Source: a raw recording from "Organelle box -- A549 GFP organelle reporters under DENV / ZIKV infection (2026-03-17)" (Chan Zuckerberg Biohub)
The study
Live A549 human lung adenocarcinoma cells, each well carrying one GFP-tagged organelle marker, were imaged in 3D every 6 h on a spinning-disk confocal, uninfected or infected with dengue or Zika virus. The collection allows one marker to be compared across conditions.

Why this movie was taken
It is one of 9 dengue fields of this marker, all from well C2; fields may overlap and are not independent replicates. Nobody chose it for what it shows, and it may be uneventful. Two grey panels show the same field. Left: GFP-tagged H2BC21, a chromatin marker, as a maximum projection that may not span the cells' whole depth, with gamma 0.7; the brightest parts can saturate. Right: label-free phase, one plane, reconstructed from brightfield. 0.353 µm per pixel. Five frames, at 0, 6, 12, 18 and 24 h after the first frame; filming began a few hours after virus was added, dose not given. No channel reports which cells are infected. Cells can move, divide or detach unseen between frames. Contrast is fixed; bleaching, drift and focus are uncorrected.

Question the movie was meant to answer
Do the number, shape and chromatin appearance of the nuclei, and the look of the cells in phase, change over 24 h in a dengue-infected well, and if so how?

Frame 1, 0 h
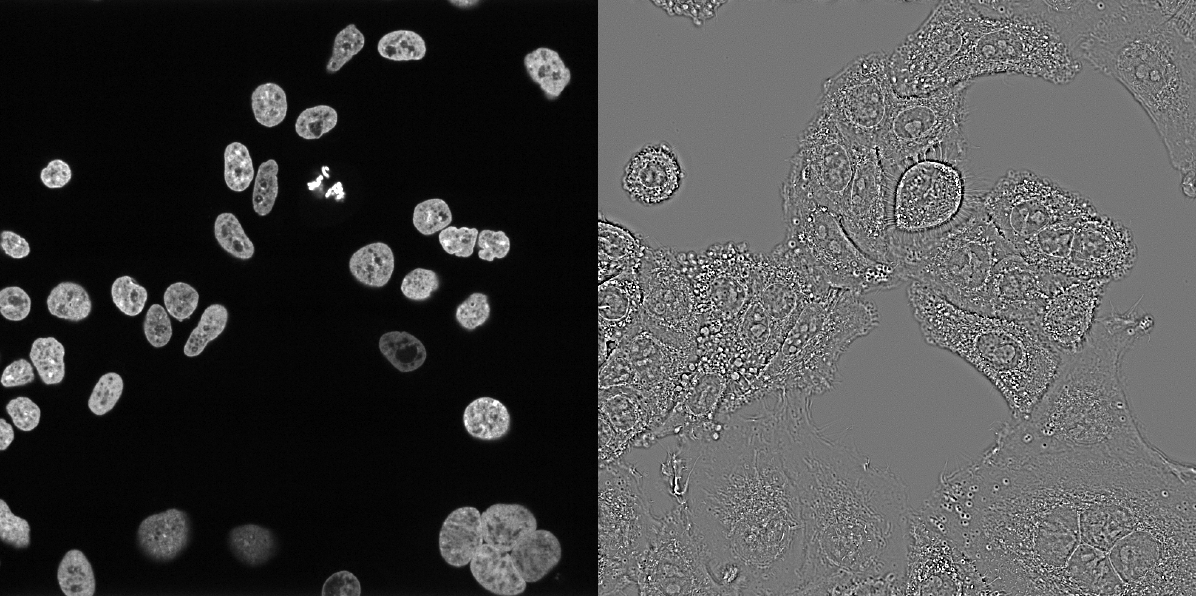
A549 cells are epithelial-like lung adenocarcinoma cells that spread, crawl and divide as loose islands. Here GFP-H2BC21, a core histone built into nucleosomes, reports where DNA is packed, while phase shows cell bodies and granules. Dengue is a positive-strand RNA virus that copies its genome on remodelled ER membranes in the cytoplasm, although other work finds its capsid and NS5 proteins in nuclei, and capsid can bind core histones and hinder nucleosome formation in liver cells [PMC3164731]. The experiment asks whether infection alters division, survival or chromatin, but nothing here marks which cells are infected.

At this point most cells are in interphase and attached. Their roughly three dozen nuclei are mostly smooth ovals with mottled chromatin and dark, histone-poor holes, the larger ones probably nucleoli. One cell in the upper island has rounded up, its chromatin compacted into several intensely bright, separate clumps. The large, intact, smooth-edged body favours mitosis, probably a disordered one given the scattered clumps, but early apoptosis is possible. A very large, flat cell holds a cluster of four large, closely pressed nuclei, suggesting failed cytokinesis or fusion before filming. A small isolated cell is round but keeps an uncondensed nucleus, so it is poorly spread rather than mitotic. Droplet-like granules crowd the left island; their identity is unknown, and none of this can yet be assigned to dengue.

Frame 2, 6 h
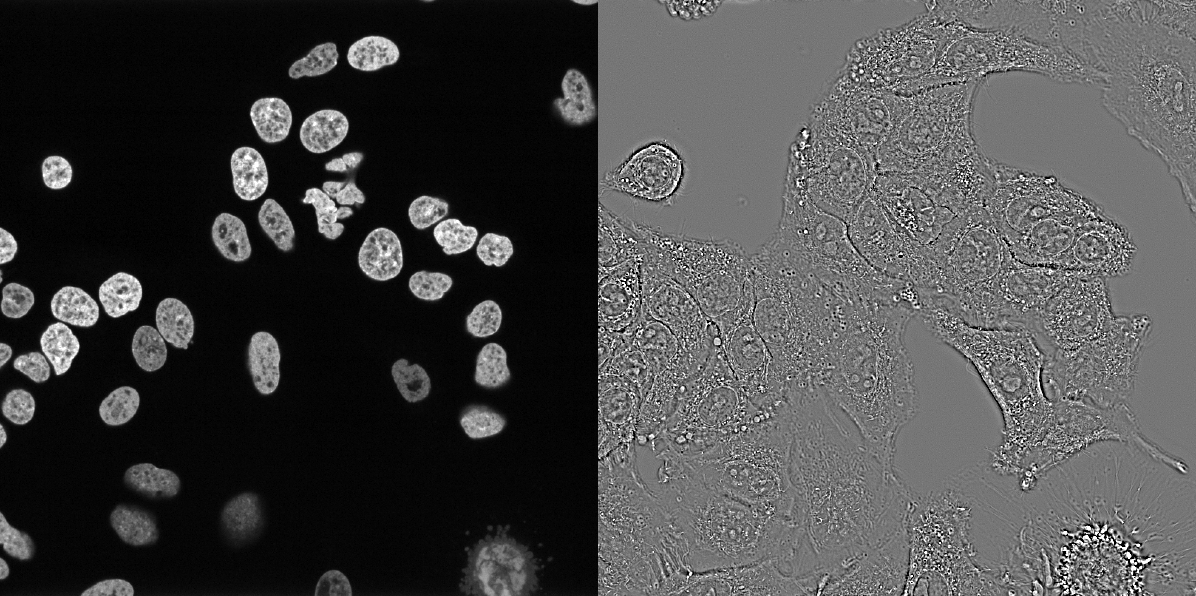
The rounded cell of the first frame has left mitosis with its genome badly partitioned. Its compact clumps have decondensed into a cluster of small, lobed nuclear pieces with interphase-like texture, and a faint histone-positive strand, probably a chromatin bridge, links the uppermost piece to the ones below. Its neighbourhood in phase is flat again, so apoptosis now looks unlikely. Multipolar division or mitotic slippage, with envelopes re-forming around scattered chromosomes, would explain this. Two separate patches of granules now lie on opposite sides of the cluster, which hints at two daughters, but whether cytokinesis finished is unclear.

The giant multinucleate cell has pulled in, leaving radiating retraction fibres around a granular, blebbing mass at the edge of the field. Its four nuclei have collapsed into one mass of coarse chromatin pieces, and histone now also fills the surrounding cell body and its surface blebs, about nine times brighter than the cytoplasm of the mitotic cell at 0 h. Histone escaping from chromatin and blebbing both favour death over mitotic rounding, though part of the cell lies outside the view.

Most other nuclei remain intact and mottled, and their number, about 40, has hardly changed. Cells have crawled to bridge the islands, and the isolated round cell now extends a point. Infection cannot be inferred.

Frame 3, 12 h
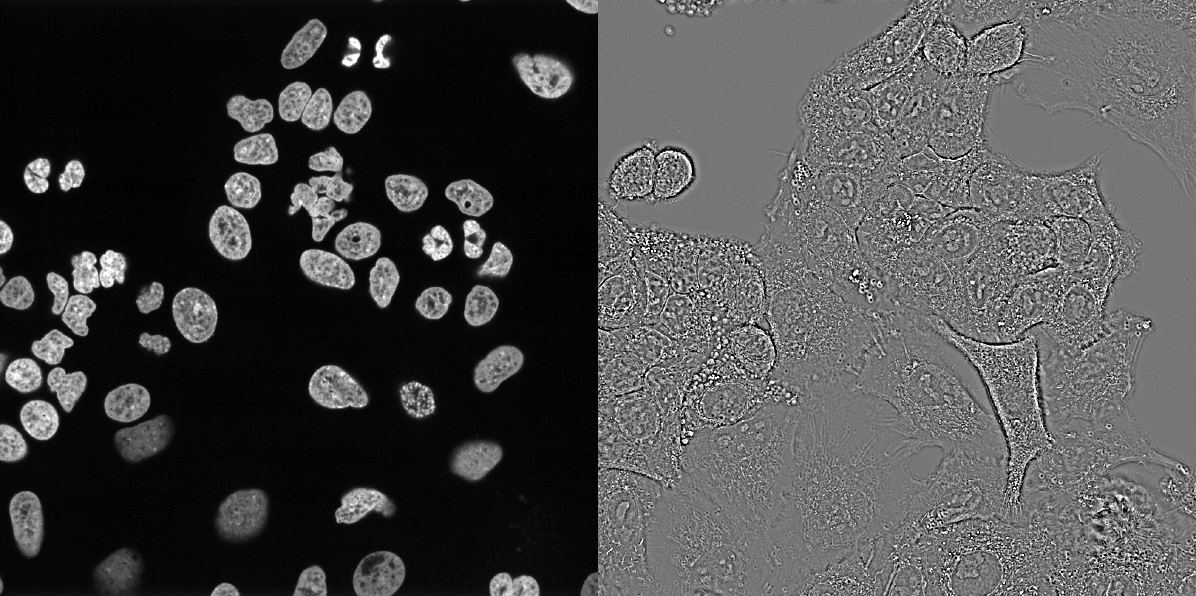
Proliferation now dominates: cells have gone through mitosis across the islands, raising the nuclei in view from about 40 to about 55. The isolated round cell has divided into two touching daughters, and several close pairs of small, lobed nuclei in the left and right islands look like sisters in early G1, whose envelopes have re-formed around chromosomes but not yet smoothed and expanded. At the upper edge, two compact histone-rich plates lie in adjoining rounded cells, caught in telophase during cytokinesis.

The mis-segregated chromatin persists in flat, attached cytoplasm. Its pieces have spread apart slightly, a line resembling a cell border now runs between an upper and a lower group, and a small, faint histone-positive body beside the upper group may be a micronucleus. The error has been tolerated for now. The shrunken giant cell's nuclear body has vanished, leaving a few faint specks and a disrupted granular patch; this strengthens death over mitosis. In a narrow, retracted cell, chromatin has gathered into evenly spread, coarse bright foci within a regular nuclear outline. That pattern favours prophase, with chromosomes condensing before envelope breakdown, over early apoptotic condensation.

Infection has not stopped division in this field, though the dividing cells may be uninfected.

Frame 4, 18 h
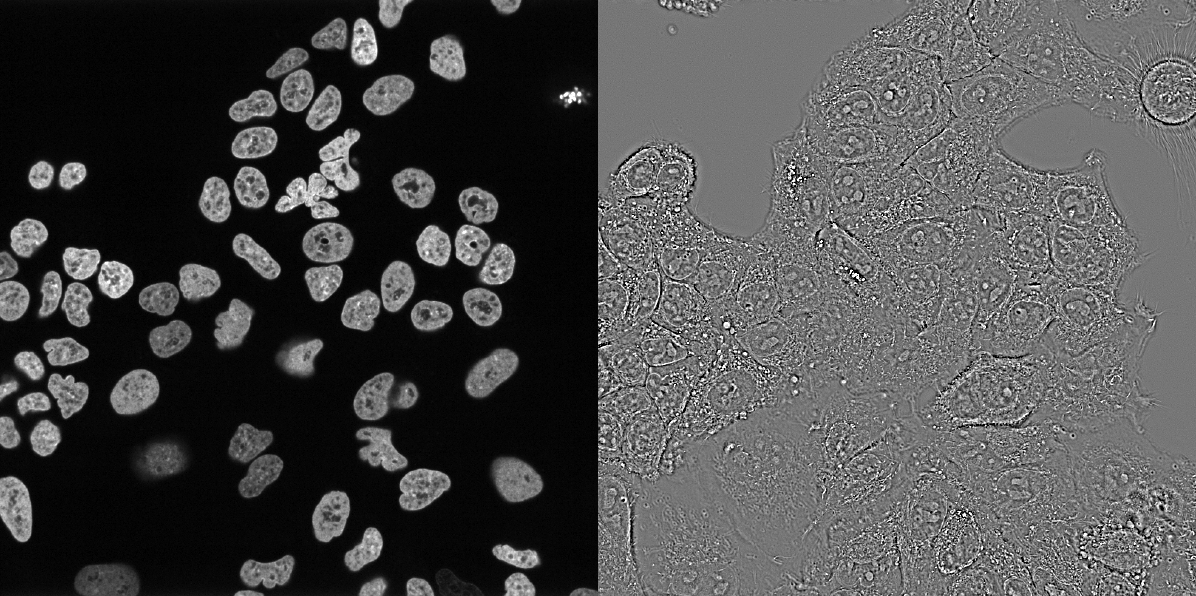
The population is still dividing, and most of the new daughters are settling into G1. Nuclei in view rise from about 55 to about 70, though crawling across the borders adds some. The small, lobed sister nuclei at the right have rounded and enlarged, from about 115 to about 160 µm², with clear histone-poor holes, as decondensing chromatin and nuclear import would produce. The telophase plates have given way to interphase nuclei. Cells now fill the gap between the islands, and the isolated daughters touch the left sheet.

Where a flat cell lay at the upper right, a round cell now holds very bright, separate chromatin clumps. Its smooth outline and radiating retraction fibres favour prometaphase, although early apoptosis remains possible. Where the cell with coarse chromatin foci stood, a raised cell body now contains two adjoining interphase nuclei. The foci were therefore most likely prophase chromosomes and the cell has divided, although a neighbour moving in cannot be excluded.

The mis-segregated chromatin now forms an upper and a lower lobed cluster, each beside its own patch of granules, so the faulty mitosis probably gave two cells that share the error. The small histone-positive body still lies beside the upper one. Other deeply lobed nuclei have appeared lower down, perhaps from faulty mitoses or squeezing. No uniform, field-wide chromatin change suggests a dengue effect.

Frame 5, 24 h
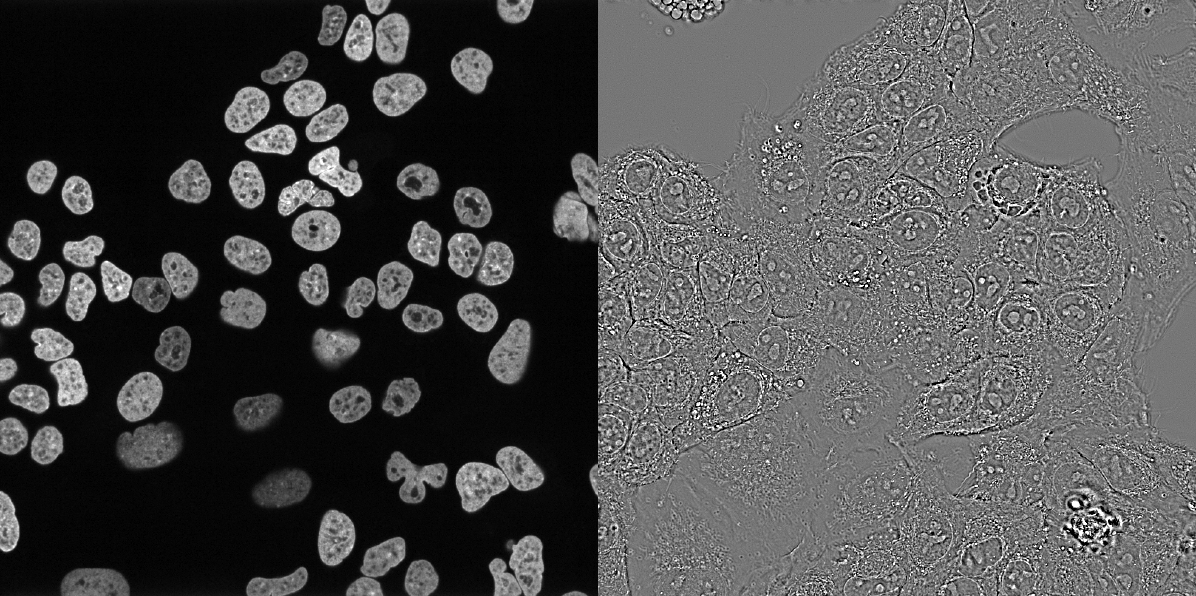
The population has moved from a burst of division into interphase growth and spreading. Nuclei stay near 70 and none shows clear mitotic chromatin. The recent sisters at the left and the formerly isolated pair are larger and smoother, as expected with decondensation and nuclear import, while spreading cells have reached the right border and enclosed the remaining gap. The two nuclei in the raised cell body are now similar in size with a border between them, which supports their being sisters from the 12 h prophase cell.

The round, clumped-chromatin cell at the upper right is gone, and flat cells cover the area. Large nuclei at the right border may be its products, but mitotic exit, detachment and departure cannot be separated.

A distinct border now divides the mis-segregated chromatin between two neighbouring cells. Each holds fewer, fuller lobes, and the upper one keeps a small separate histone-positive body, probably a micronucleus. A lower nucleus has become a three-lobed cloverleaf, so abnormal nuclear shape is tolerated here.

One cell beside the gap has newly ringed its intact nucleus with large, clear vacuoles. A cell at the left margin of the upper island carries small refractile droplets, but similar droplets lined that margin earlier. A compact granular clump without clear histone signal at the lower right is probably dead-cell debris. Stress or dengue could contribute, but over 24 h the field mainly shows growth, with no uniform chromatin change. Attribution needs an infection marker.

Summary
A549 cells pack DNA around histones, including the tagged H2BC21, so the marker reports chromatin through interphase and mitosis. At 0 h, about three dozen mostly smooth interphase nuclei lay in loose islands, with one rounded cell holding scattered, condensed chromatin. By 6 h that chromatin had decondensed into irregular pieces, probably after a faulty mitosis. A giant cell with four nuclei had collapsed by then, with histone spread through its body and surface blebs. Its nuclear body was gone by 12 h, probably through death.

Between 6 and 12 h many cells divided. Telophase plates and small paired nuclei at 12 h show this, and nuclei in view rose from about 40 to about 55. By 18 h about 70 were in view and most daughters were in interphase, while another rounded cell held condensed chromatin. By 24 h no clear mitosis remained, the count was still near 70, and spreading cells had joined the islands and narrowed the remaining gap. The mis-segregated chromatin persisted as fuller lobes, now shared between two neighbouring cells, and one cell had become strongly vacuolated.

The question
Partly answered. Nuclei in view nearly doubled from 0 to 24 h, almost all between 6 and 18 h. The 12 h frame directly supports division, although migration across the borders adds to the count. Most nuclei stayed oval and mottled with histone-poor holes, and their typical size and chromatin contrast barely changed. Changes in shape and compaction were confined to individual cells: condensed, probably mitotic cells (0, 12 and 18 h), one probably dying cell (6 h), young daughters (12 h), and persistently lobed nuclei (6 to 24 h). In phase, cells became more confluent; one probably died (6 to 12 h), and one vacuolated cell stood out at 24 h. No uniform chromatin change appeared. In two uninfected fields from another well, nuclei in view also about doubled over 24 h (26 to 60, and 23 to 45), and lobed nuclei, small extra histone bodies, clustered nuclei and mitoses occurred there too. Nothing in this field is therefore clearly specific to dengue. Infected cells are unmarked and the fields are few, so an effect on the infected cells alone could be missed.

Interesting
1. The badly partitioned chromatin seen at 6 h ended up in two attached neighbouring cells, and a small histone-positive body lies beside the upper one from 12 to 24 h. A549 cells may tolerate mis-segregation and form micronuclei. Persistence is fairly certain and division into two cells likely; the micronucleus is tentative. Imaging every few minutes with tubulin and lamin markers, then p53 and cGAS staining, would test the route and its consequences.

2. The giant cell's four nuclei collapsed into coarse chromatin pieces at 6 h while histone spread into the cell body and blebs, far above the level in mitotic cytoplasm; the nuclear body was then lost. This could be death, perhaps during an attempted mitosis of a polyploid cell. Death is likely; the mechanism is uncertain. Caspase and membrane-integrity dyes with full-depth, faster imaging would separate the routes.

3. One cell at 24 h had surrounded its intact nucleus with large, clear vacuoles that were absent at 18 h. These could be swollen endolysosomes or dilated ER, from stress or infection. Their presence is clear, but their identity and cause are unknown, and a single cell cannot show a trend. LAMP1, ER and lipid labels combined with dengue NS3 or dsRNA staining, counted against uninfected wells, would test this.

